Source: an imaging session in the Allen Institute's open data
# The cells that best signal a new picture are nearly silent when it first appears

A mouse is shown eight photographs it has never seen. Ten minutes later, a handful of excitatory neurons in its primary visual cortex each answer one of the photographs strongly, flash after flash, and almost never answer the other seven. They look like fixed detectors. Yet when their pictures first appeared, these cells did almost nothing. Their responses grew about eightfold over a few encounters, or four- to fivefold once shifts of gaze are allowed for. Meanwhile other cells near the surface grew quieter, and the total number of responses stayed the same.

This session therefore seems to catch the upper layers of cortex settling which cells will represent a new scene. The evidence comes from one hour in one mouse and rests on 15 cells, but in most of those cells the change is plain in the raw signals.

## The circuit and the experiment

Primary visual cortex receives signals from the eye by way of the thalamus, mainly in layer 4. Layer 4 drives the pyramidal cells of layer 2/3, which excite one another, share inhibition from local interneurons and project to higher visual areas. Experience is known to alter this circuit. In the task used here, new pictures recruit more excitatory cells than pictures known for many days, and those cells are less selective (Garrett and colleagues, eLife, 2020). Comparing days, however, says little about the first minutes.

The mouse was a five-month-old male whose excitatory neurons made the calcium indicator GCaMP6f. A two-photon microscope followed 172 cells about 11 times a second. There were 59 at a depth of 79 µm, near the top of layer 2/3, and 94 at 169 µm, further into that layer. Another 19, less clearly seen, lay at 375 µm, around the border of layers 4 and 5.

A picture flashed for a quarter of a second every three quarters of a second, and the mouse, head-fixed but free to run on a disc, earned water by licking when the picture changed. It had learned this task with other pictures. A few flashes were omitted. Grey screens came before and after the hour of work, and a short film closed the session.

An "encounter" here means one unbroken run of the same picture, typically 13 flashes, and encounters are compared on their first ten flashes. Each picture had 30 to 34 encounters, typically 74 seconds apart. A cell "answers" a flash when it produces a detectable calcium event within half a second. Such events probably reflect bursts, so a quiet cell may still fire single spikes.

By that measure the cortex was sparse. An average flash was answered by 2% of the cells. Although 131 cells (76%) distinguished among the pictures better than chance, most did so fitfully, typically answering 7% of the flashes of their favourite.

## A few specialists emerge within ten minutes

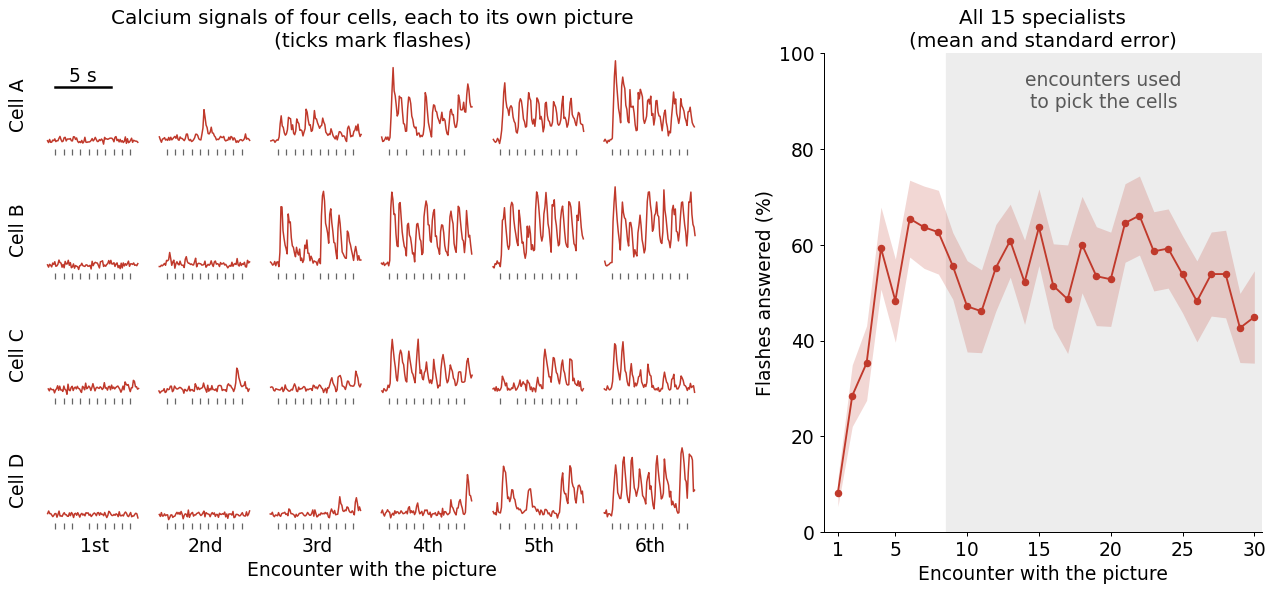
Fifteen cells stood out by answering at least 30% of the flashes of one picture from its ninth encounter onward. Call them specialists; the figure shows four of the clearest. Nine lay at 79 µm and six at 169 µm, and between them they covered seven of the eight pictures. Once established, the typical specialist answered 45% of all flashes of its own picture and 0.3% of the flashes of the others.

The early encounters played no part in picking these cells. On the first encounter the specialists answered only 8% of the flashes, and eight of them answered none of the first ten. The figure rose to 29% on the second encounter, 35% on the third and 59% on the fourth, which came at about minute ten, after 42 to 143 flashes of the picture. Over encounters five to eight it held at 60%. All 15 cells rose. The line around the group is arbitrary, but a looser one gives the same result: 29 of 32 cells rose, from 10% to 40% on average.

The cells did not switch on together, even when they saw the same flashes. On the second encounter with its picture, cell A answered one flash in ten while another specialist for that picture answered nine. Nor did they become generally more excitable, because their answers to other pictures fell from 2.1% to 0.9% of flashes.

Gaze explains part of the rise. Eye movements shift the picture across a cell's receptive field, and seven specialists first met their picture with the eye in a position it seldom took again. With gaze, pupil and speed matched, however, answers still rose from 9% to 41%, though a few cells no longer rose.

The other ordinary explanations fall short. Running speed barely changed over this period (11 against 10 cm/s), and pupil area changed by 4%. The tissue was drifting slowly, but the specialists' resting brightness, a rough guide to focus, typically changed by only 2% against their surroundings, and one cell grew strongly while it dimmed. The flash response of the surrounding mesh of axons and dendrites, the neuropil, stayed level. Finally, cells picked from the middle of the session were weak on the first encounter (13%) but not on the last (52%), so the rise is not a by-product of picking winners.

One possible mechanism is that a small initial advantage gets amplified. Even on the first encounter the specialists answered their eventual picture more than the others (8% against 2%), although only about half of them yet favoured it. Synapses that help a cell fire may strengthen, making it fire more the next time. Strengthening was not measured here, and a gradual release from inhibition could look the same. The speed is notable, because the best-studied effect of familiarity in mouse visual cortex, a growth of the field potential evoked by a repeated grating, appears only after hours that include sleep (Montgomery and colleagues, Frontiers in Neural Circuits, 2022).

## Responses concentrate in fewer cells

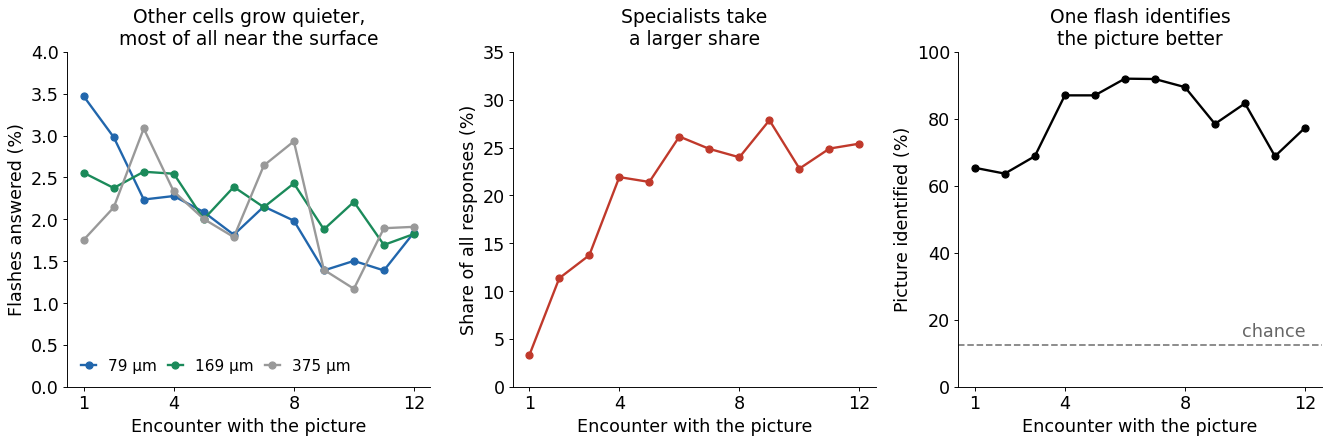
A simple count of responses concealed this change. Cells answered 2.8% of flashes on the first encounter and 2.7% on encounters five to eight. But the specialists' responses to their own pictures went from 3% to 24% of all responses, and the fraction of cells taking any part in an encounter fell from 17% to 13%. It fell for every picture. Because the specialists' events were large, the summed size of all events rose by about two thirds.

The loss was clear only near the surface. At 79 µm the remaining cells dropped from answering 3.5% of flashes to 2.0%, with 30 of the 50 falling. They reached 1.1% by the end of the hour, but their activity on the grey screen also more than halved, so this slower decline was not peculiar to the pictures. At 169 µm the early drop was small, from 2.6% to 2.2%, with as many cells rising as falling. The few deep cells showed no drop.

Early prominence was a weak guide. On first encounters there were 37 cases of a cell answering at least 30% of a picture's flashes. These cells still answered 16% on encounters five to eight, well above average, but only two became specialists for that picture. By the sixth encounter, 13 of 36 such cases were specialists.

The new arrangement was easier to read. A single flash's activity identified the picture 66% of the time over the first three encounters, judged against the patterns of the following encounter, with chance at 12.5%. This rose to 90% over encounters five to eight and averaged 81% afterwards. Without the specialists it rose only from 57% to 65%.

In monkey inferotemporal cortex, long familiarity lowers the average response of putative excitatory cells while raising their best response. Models reproduce this by strengthening synapses onto strongly firing cells and weakening the rest (Lim, eLife, 2019). Something similar may start within minutes in mouse layer 2/3, although here the average had not fallen. The specialists might quieten their neighbours through shared inhibition. The neighbours might equally be habituating on their own, since they also declined for the one picture with no specialist in view.

The mouse did not wait for any of this. It reported nine of the first ten changes that were scored, and its reaction time was about 0.4 seconds both before and after the specialists emerged. Licks at unchanged pictures did fall, from 16% of repeats in the first ten minutes to about 10%. Noticing a change evidently does not need a settled set of specialists.

## The new responses also come sooner

Thirteen specialists responded often enough in the first three encounters to be timed. Their activity then reached half its peak about 145 ms after the picture appeared, on average. From the ninth encounter to the middle of the session it did so at about 107 ms. Ten cells became faster and none slower, and those that began latest gained most. Later responses were nearly as fast (112 ms) when matched in size to the early ones. Other selective cells gained only about 9 ms.

These timings are averages over many flashes and are finer than a single imaging frame, so the shift is more trustworthy than the absolute values. It is what stronger input would produce. A cell that at first crosses threshold only after input has accumulated, perhaps with help from its neighbours, may come to fire on the first wave from layer 4.

## Preferences last, but strength wanders

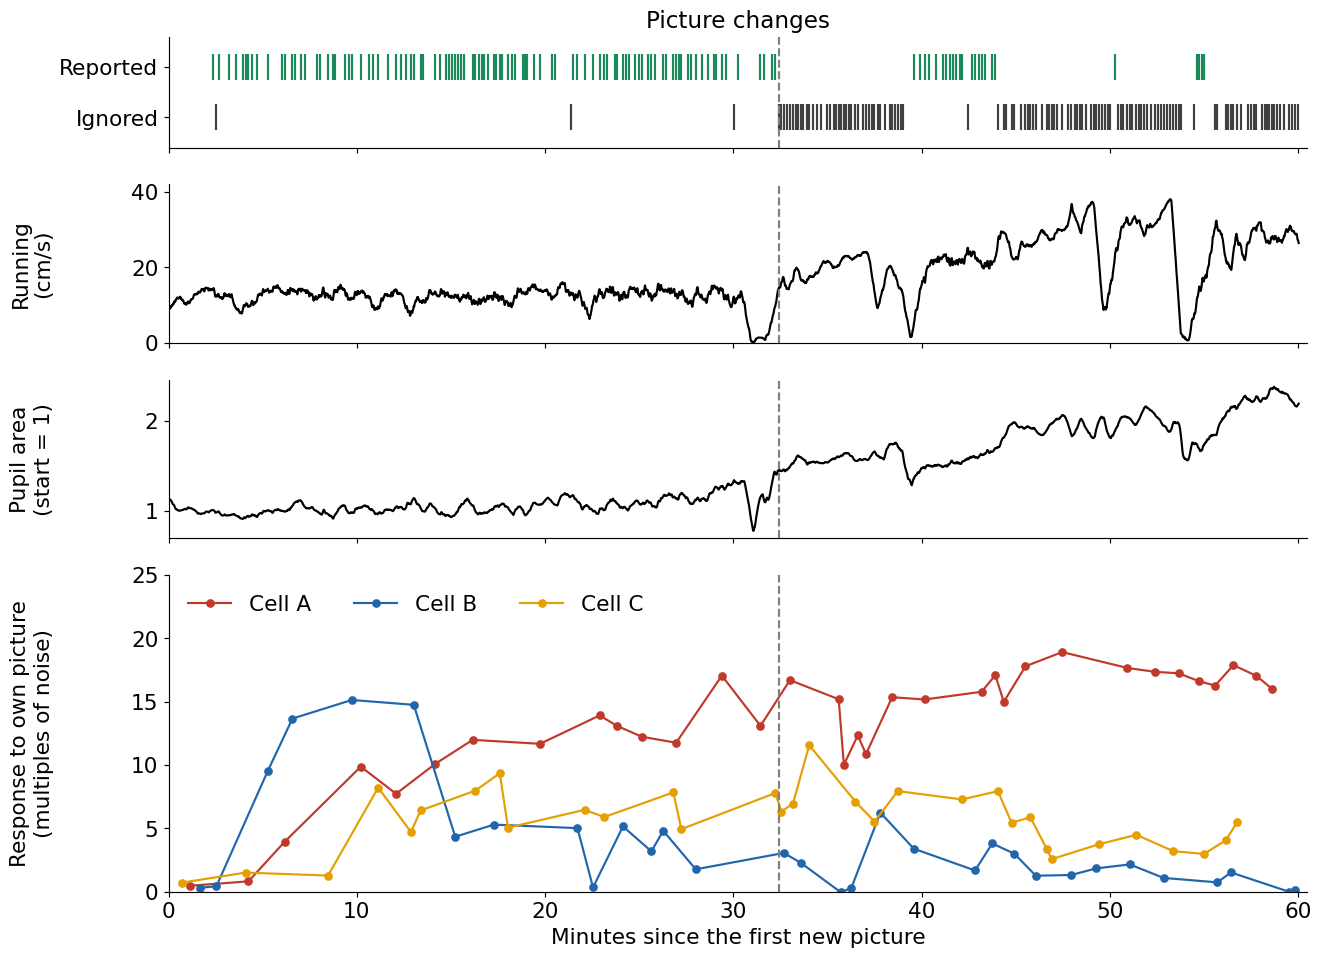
Every specialist preferred the same picture in both halves of the hour. Among all selective cells, 71% kept their favourite from one half to the other, against 86% between alternate encounters. Much of the turnover is therefore the noise of rare responses, though some may be slow change.

Strength was much less stable, as the bottom panel shows. Cell A kept growing for most of the hour. Cell B lost about 70% of its response between minutes 13 and 15 and never regained it. Between minutes 10–30 and the last 20 minutes, three specialists lost more than two thirds of their response and three more than doubled it.

Continued competition among cells could cause this, but here two dull explanations have real support. Eye position predicted the strength of the response from one encounter to the next in nine of the 15 specialists. Cell B's jump at minute five came as the gaze shifted one way, and its sudden fall as the gaze shifted back. The tissue also crept sideways by about two and a half cell widths during the hour and probably moved in depth too. Unlike the early growth, the late changes tended to follow each cell's resting brightness (rank correlation 0.51), and cell B dimmed more than any other specialist. The late wandering cannot safely be called plasticity.

## A picture leaves a trace that takes about a minute to fade

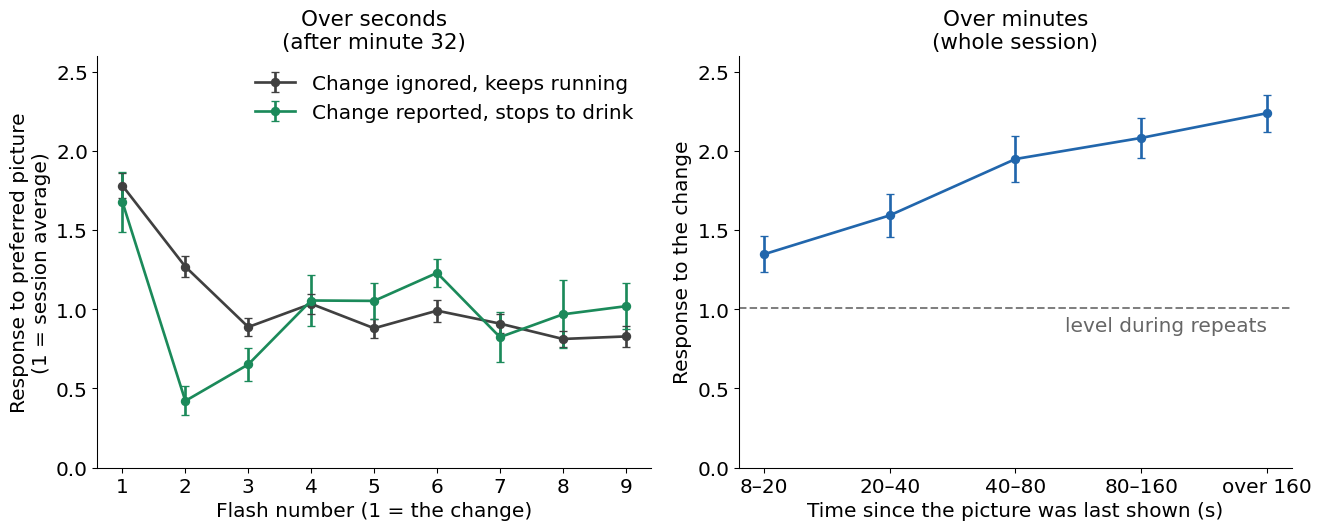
Selective cells in the upper two planes were 1.9 times as likely to answer their picture when it had just replaced another as on its fifth to tenth flash. Most of the drop was over by the third flash. Across all depths, 52 of the 131 selective cells declined significantly with repetition. Such adaptation is standard in this task. It has been modelled as short-term depression of synapses, which gives the circuit a memory of a few seconds (Hu and colleagues, PLoS Computational Biology, 2021).

Recovery here took far longer than that, although other pictures filled the interval. When a picture came back within 20 seconds, the response to the change was only about 1.35 times the usual level during repeats. After 40 to 80 seconds it was 1.95 times. Longer gaps added little that was certain, giving about 2.2 times after more than 160 seconds. The relation held after allowing for picture, time in the session and the mouse's response. It was weaker but still present among ignored changes. By contrast, which picture came immediately before made no detectable difference in any cell, though there were few examples of each pairing.

A cell's response thus reflects how recently its own picture was seen. A slowly recovering component of synaptic depression, or a slow potassium current in the cells that fired, could carry this trace. It also sharpens the first finding. On adaptation alone, the first encounter should have given the largest response of the day, so the specialists grew against an opposing process.

## The cortex keeps reporting after the mouse stops working

For 32 minutes the mouse missed almost nothing, reporting 103 of 106 changes, although it often licked too early as well. Then, having drunk about 0.75 ml, it ignored 41 in a row. It came back for five minutes, reporting 19 of 20, and responded to only five of the last 86. It was not drowsy. By that last stretch its running speed had risen from 13 to 29 cm/s and its pupil area had nearly doubled, as the whole-hour figure shows.

The cells went on identifying the incoming picture, with 96% accuracy on reported changes and 97% on ignored ones, given patterns from the rest of the session. Specialists answered 55% and 54% of flashes in the two kinds of encounter. Reported changes drew 16% more responses from the cells that preferred the picture, but they also came earlier in the day. After minute 32 the ratio of reported to ignored was 0.94 (95% interval 0.75 to 1.17). One difference remained: the population pattern separated a change from the preceding repeat better when the mouse responded, scoring 0.80 against 0.68 on a scale where 0.5 is chance. That comparison has only 24 reported changes and may include signals of movement. Most probably the misses arose beyond this circuit, in a sated animal.

The larger effect of behaviour came after the decision. When the mouse stopped to drink, responses to the next two flashes were half those after an ignored change in the same period (ratio 0.50, interval 0.37 to 0.63). They recovered by the fourth flash, as running resumed. The eye stayed open. Water may be unnecessary, since stopping to lick without reward also lowered responses, though mostly in a few long bouts. Standing still without licking lowered them by about a fifth, and merely slowing did little.

Locomotion is known to raise visual responses in these cells (Pakan and colleagues, eLife, 2016), and an abrupt stop may briefly withdraw that boost. Brain movement could also contribute, because over the same two seconds the tissue lurched sideways by a third to a half of a cell width. Either way, on rewarded trials part of what looks like fast adaptation belongs to the act of stopping to drink.

## Most cells that ignore the pictures respond to something else

Forty-one cells showed no reliable preference among the pictures. Yet 26 of them (63%) followed the film reproducibly across its ten showings, as did many picture-selective cells. Their typical activity rose from 0.7 events a minute during the task to 3.5 during the film. Only 15 cells, 9% of the total, neither distinguished the pictures nor followed the film, and all of them were active at times.

Eight pictures probably just miss what most of these cells are tuned to. Their apparent liking for the film is partly built in, because a cell must be active at some point to be found at all, and some may have drifted into focus late. Truly silent neurons go uncounted.

The specialists, for their part, were not hyperactive cells. On the opening grey screen they produced 0.7 events a minute, close to the 0.9 of other selective cells. Nor did they come to fire in expectation of their picture. When its flash was omitted they answered less than 1% of the time. The whole population fell from 2.1% of cells active to 0.4% on omissions, and only one deep cell was reliably more likely to answer an omission than a flash.

## What remains open

In this mouse, the first response to a new picture was a poor guide to which cells would carry it ten minutes later. That this is learning is an interpretation. All eight pictures were new at once and arrived with the start of the task, so exposure cannot be separated from time spent working, and the early encounters were nearly all rewarded. The staggered, picture-specific growth argues against a simple warm-up but does not exclude one. If the growth is learning, a picture introduced halfway through a session should recruit its own specialists over a few encounters, while a familiar picture should find its specialists ready from the first flash.

